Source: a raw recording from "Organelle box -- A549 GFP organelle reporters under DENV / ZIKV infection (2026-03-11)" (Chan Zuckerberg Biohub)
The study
Live human lung adenocarcinoma cells (A549), each well carrying one GFP-tagged organelle marker, were imaged in 3D every 6 hours on a spinning-disk confocal in two uninfected control wells, a dengue-infected well and a Zika-infected well. The collection allows organelle markers and cell appearance to be compared between conditions. Nobody chose this recording for what it shows, so it may be uneventful.

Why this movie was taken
It is one of nine fields of the dengue well C4 filmed with this marker; fields may overlap and are not independent replicates. Left: GFP-tagged RPL36, a marker for ribosomes, as the archive's maximum projection, which may not span the cells' whole depth; gamma 0.7, and the brightest parts can saturate. Right: label-free phase, one plane, of the same field. 0.353 µm per pixel. Only 4 frames, at 0, 6, 12 and 18 h after the first; filming began a few hours after virus was added, exact delay and dose not given. No channel reports which cells are infected. Cells can move, divide or detach unseen between frames. Display contrast is fixed; bleaching, drift and focus are not corrected.

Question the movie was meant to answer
Do the distribution or brightness of the RPL36 signal, or the cells' number and appearance in phase, change over 18 h in the dengue-infected well, and if so how?

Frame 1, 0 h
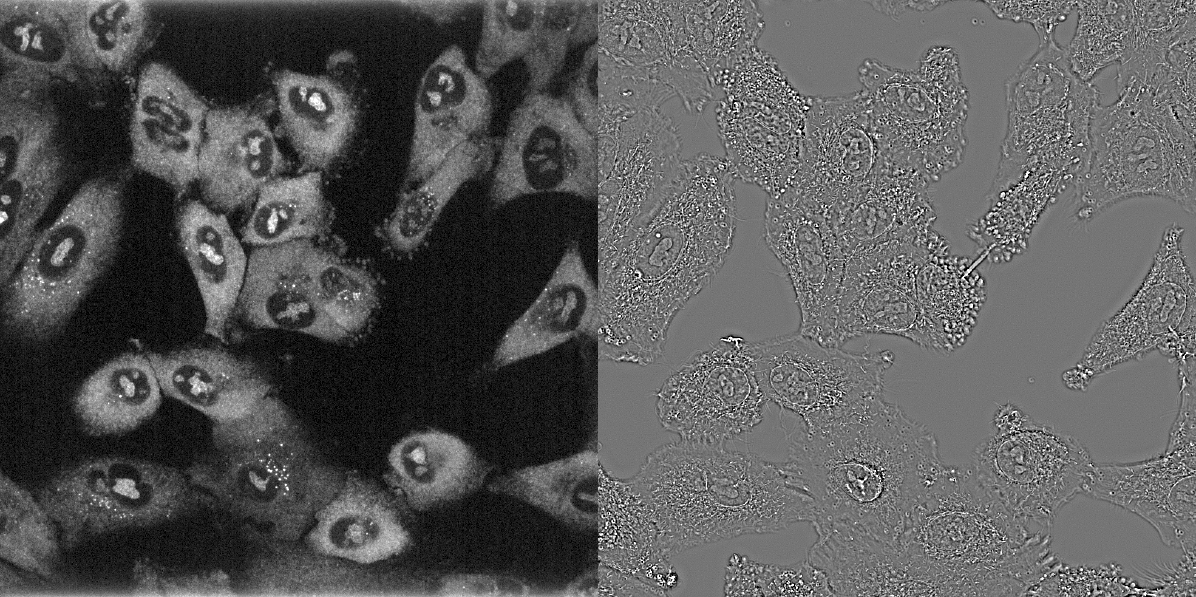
These A549 cells are making ribosomes, and GFP-RPL36, a protein of the large subunit, marks both ends of the production line. RPL36 made in the cytoplasm is imported into the nucleus, joins pre-60S particles in the nucleolus, and returns to the cytoplasm within exported subunits. Accordingly, most cells show bright, lobed nucleoli in a dark nucleoplasm, surrounded by a diffuse cytoplasmic pool. The dark nucleoplasm suggests that little RPL36 lingers there between import, assembly and export, although the tag cannot distinguish assembled ribosomes from free protein.

Dengue replicates on ER membranes and relies on host ribosomes to translate its RNA genome; other work shows it can also repress host translation. The time course asks whether this burden alters ribosome distribution, nucleoli or cell survival.

Now, a few hours after virus addition, the cells are mostly attached and spread in subconfluent islands, with nuclei and nucleoli visible in phase. They already differ: some nucleoli are dim, and several cells carry bright puncta near the nucleus, possibly lysosomes holding ribosomal material or autofluorescent granules. A few have granular cytoplasm and beaded, bleb-like margins, probably stress or membrane retraction. Without an infection reporter, none of these traits can be assigned to dengue.

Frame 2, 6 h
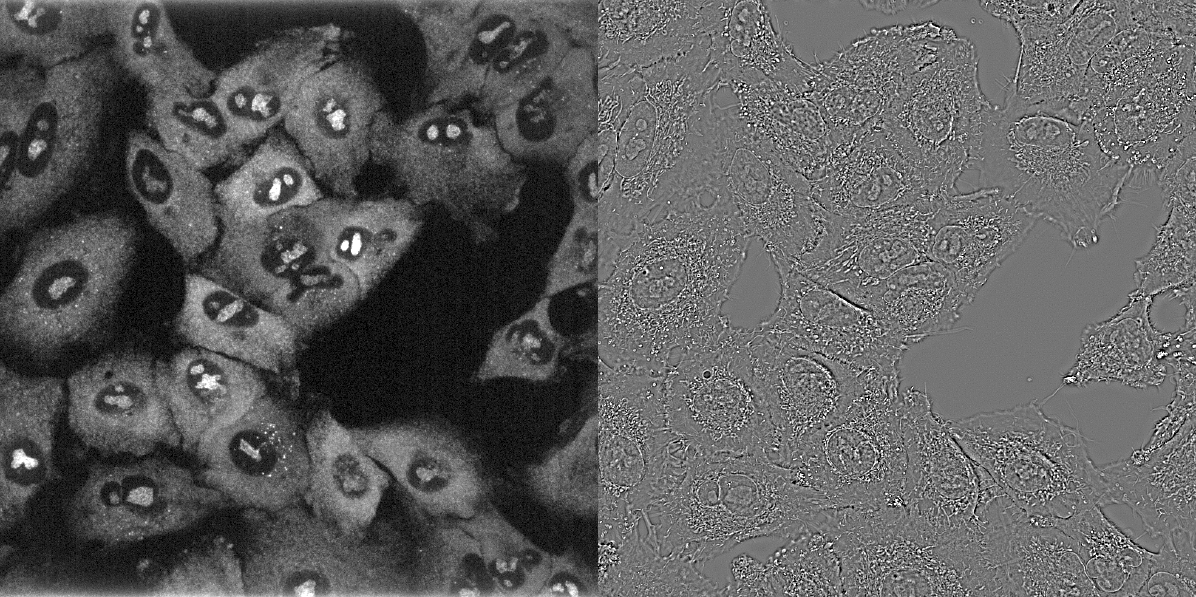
The A549 cells have spread and closed ranks over these 6 h while keeping ribosome production organised. Islands that were separated by gaps now meet along broad contacts, cell-free area has fallen from roughly a fifth to a tenth of the field, and most beaded margins have given way to smooth, flat lamellae. That makes the earlier beading look largely reversible, probably recovery from handling or inoculation rather than the start of cell death. Cells crawling in and unseen divisions could both have helped fill the space.

RPL36 still concentrates in lobed nucleoli against dark nucleoplasm, so nucleolar delivery and 60S assembly have not visibly collapsed. The cytoplasmic pool looks dimmer in some widely spread cells, perhaps because the same ribosomes occupy a thinner, larger area; bleaching or lower expression would look similar. Perinuclear puncta are fewer overall but persist beside one nucleus, arguing against a general build-up. One central cell has a strongly bent nucleus with dim nucleoli, and its neighbour carries a small separate nucleus-like body. Squeezing by neighbours could bend a nucleus, but a cell with a small satellite nucleus or lobe was already present, in looser surroundings, at 0 h, so an earlier faulty division is as likely. None of this identifies a dengue effect.

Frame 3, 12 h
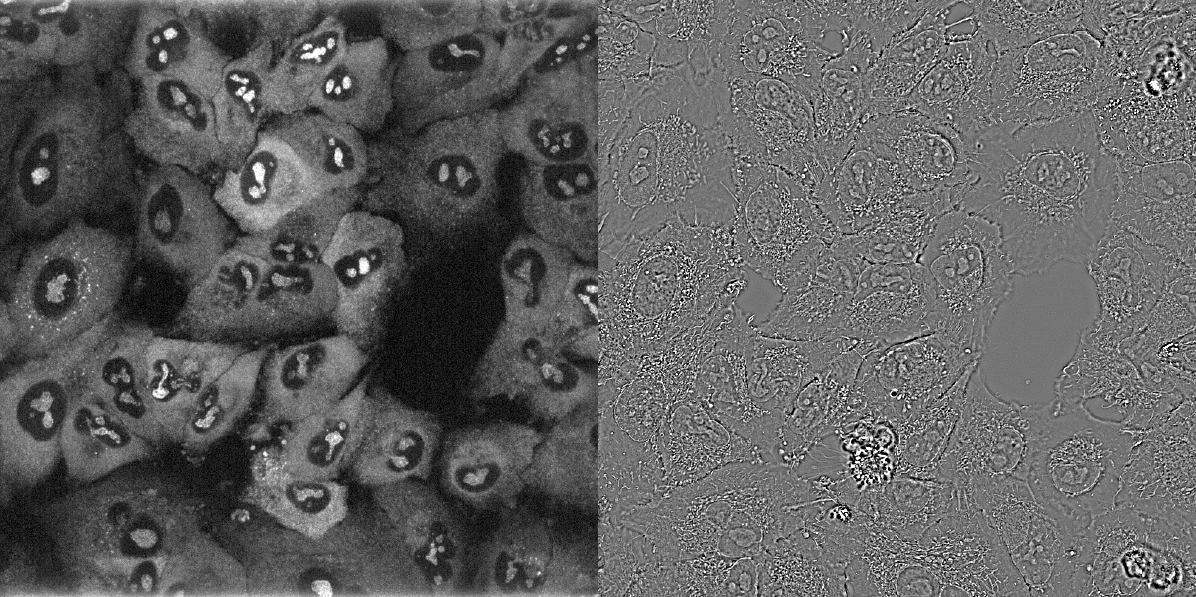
The A549 layer is still filling in, while refractile debris, probably from dead cells, has appeared on it. The large gap has narrowed, leaving only about 3% of the field empty, and visible nuclei have risen from about 32 to 43. More compact cells with smaller nuclei fill several neighbourhoods, which fits unseen divisions as well as crawling. Three clumps of refractile, blebbed material, absent at 6 h, now sit on or between flat cells. One overlies speckled RPL36 and bright granules, as expected if a cell broke up with its ribosomes inside, probably by apoptosis. It lies near where the puncta-bearing cell was at 6 h, but six hours is too long to say they are the same cell, and the speckles could belong to a living cell underneath. Another clump lies over an intact nucleus, so some debris may have settled from elsewhere. Dengue can kill cells, yet scattered death also occurs in uninfected cultures.

Intact cells keep bright, lobed nucleoli and a diffuse cytoplasmic pool, so ribosome assembly shows no general failure. Puncta are again prominent around the nucleus of one large cell that carried them at 0 h and had fewer at 6 h, so they fluctuate within a cell rather than simply building up. Indented, multilobed nuclei persist in the central group, making transient squeezing a less complete explanation; abnormal division is another possibility.

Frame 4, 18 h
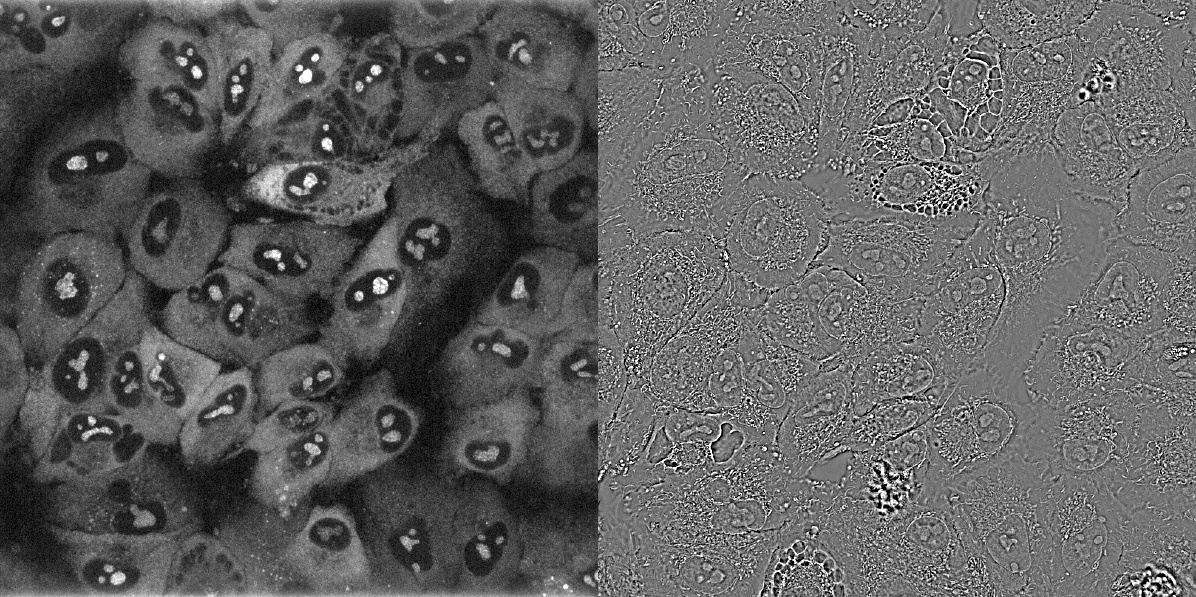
Five A549 cells have filled with large vacuoles, a new cytoplasmic change that reaches three adjoining cells and two isolated ones. Cells in the same places had smooth, granular cytoplasm at 12 h, so the swelling developed within 6 h. The vacuoles are phase-outlined, range from a few micrometres to more than 10 µm across and exclude RPL36, so ribosome-bearing cytoplasm is squeezed between spaces that are probably membrane-bound and fluid-filled. Swollen ER is one candidate: other work describes ER-derived vacuoles in Zika-infected cells (PMC6971992). Swollen endosomes or macropinosomes could look the same, and without an infection reporter dengue remains only a possible cause.

The vacuolated cells with visible nuclei still hold bright nucleoli, so cytoplasmic damage has not visibly dispersed RPL36 from them. One brightly labelled cell, probably the smooth one seen nearby at 12 h, now carries vacuoles along its margins.

Elsewhere the layer keeps closing, as thin cells spread across the large gap, though the number of visible nuclei hardly changes. Puncta in the large cell that showed them at 12 h have faded again. Small round nuclear bodies beside central nuclei resemble micronuclei, one with RPL36 at its centre. They favour abnormal division over squeezing, but they are not a new change: similar bodies have lain beside other nuclei since the first frames.

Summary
A549 cells import RPL36 into the nucleus, assemble it into large ribosomal subunits in the nucleolus and export these to the cytoplasm. GFP-RPL36 marks this standing pattern, though not its rate: bright, lobed nucleoli, dark nucleoplasm and a diffuse cytoplasmic pool, which most cells kept throughout. At 0 h the cells formed separate islands, some with granular cytoplasm and beaded margins. By 6 h most had spread into smooth, touching sheets, so the beading was probably reversible handling stress. By 12 h the layer was more crowded, and three refractile, blebbed clumps had appeared, one over speckled RPL36; they suggest some cell death, though debris may have settled from elsewhere. By 18 h thin cells had covered nearly all of the remaining gap, and five cells had filled with large vacuoles that exclude RPL36 from parts of the cytoplasm. Their visible nuclei still held bright nucleoli. This damage therefore began without an obvious loss of nucleolar RPL36, and its cause remains unknown.

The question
The movie answers partly: it shows changes but cannot assign them to dengue. RPL36 keeps its nucleolar and cytoplasmic distribution from 0 to 18 h, except where vacuoles displace it at 18 h. Nucleolar brightness shows no steady trend. Some of the brightest compact cells dim as they spread, but different measures of the cytoplasmic pool disagree, so no general loss is established. Visible nuclei number about 26, 32, 43 and 44, through division, migration or both, while cell-free area falls from about 22% to almost none. Gaps also closed in three uninfected fields, and puncta and debris occurred in uninfected cells too, so these need not be viral. Large vacuoles separate this field best: none of the three uninfected fields showed comparable ones at 18 h, whereas another dengue field had smaller ones in a few cells. With so few fields this is only suggestive.

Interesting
Vacuolation affects clustered and isolated cells while neighbours look normal (18 h). It could reflect uneven infection, swollen ER or swollen endosomes. I am confident that vacuoles formed, but not of their origin. Count vacuolated cells in all wells, then stain for dengue NS3 or dsRNA with ER and endosomal markers.

Some cells carry indented nuclei and small nucleus-like bodies throughout (0–18 h), as do uninfected cells. These could be micronuclei, which arise spontaneously in cancer cells (PMC8990075); small vacuoles beside the nucleus could mimic some. Confidence is moderate. DNA and lamin staining, with imaging every few minutes, would decide.

Perinuclear RPL36 puncta come and go: in one large cell they are prominent at 0 and 12 h and weaker at 6 and 18 h. They might be ribosomal material in lysosomes, but autofluorescence or movement of granules within the imaged depth are alternatives. Confidence is low. Image untagged cells, co-label LAMP1, and test whether blocking autophagy removes them.

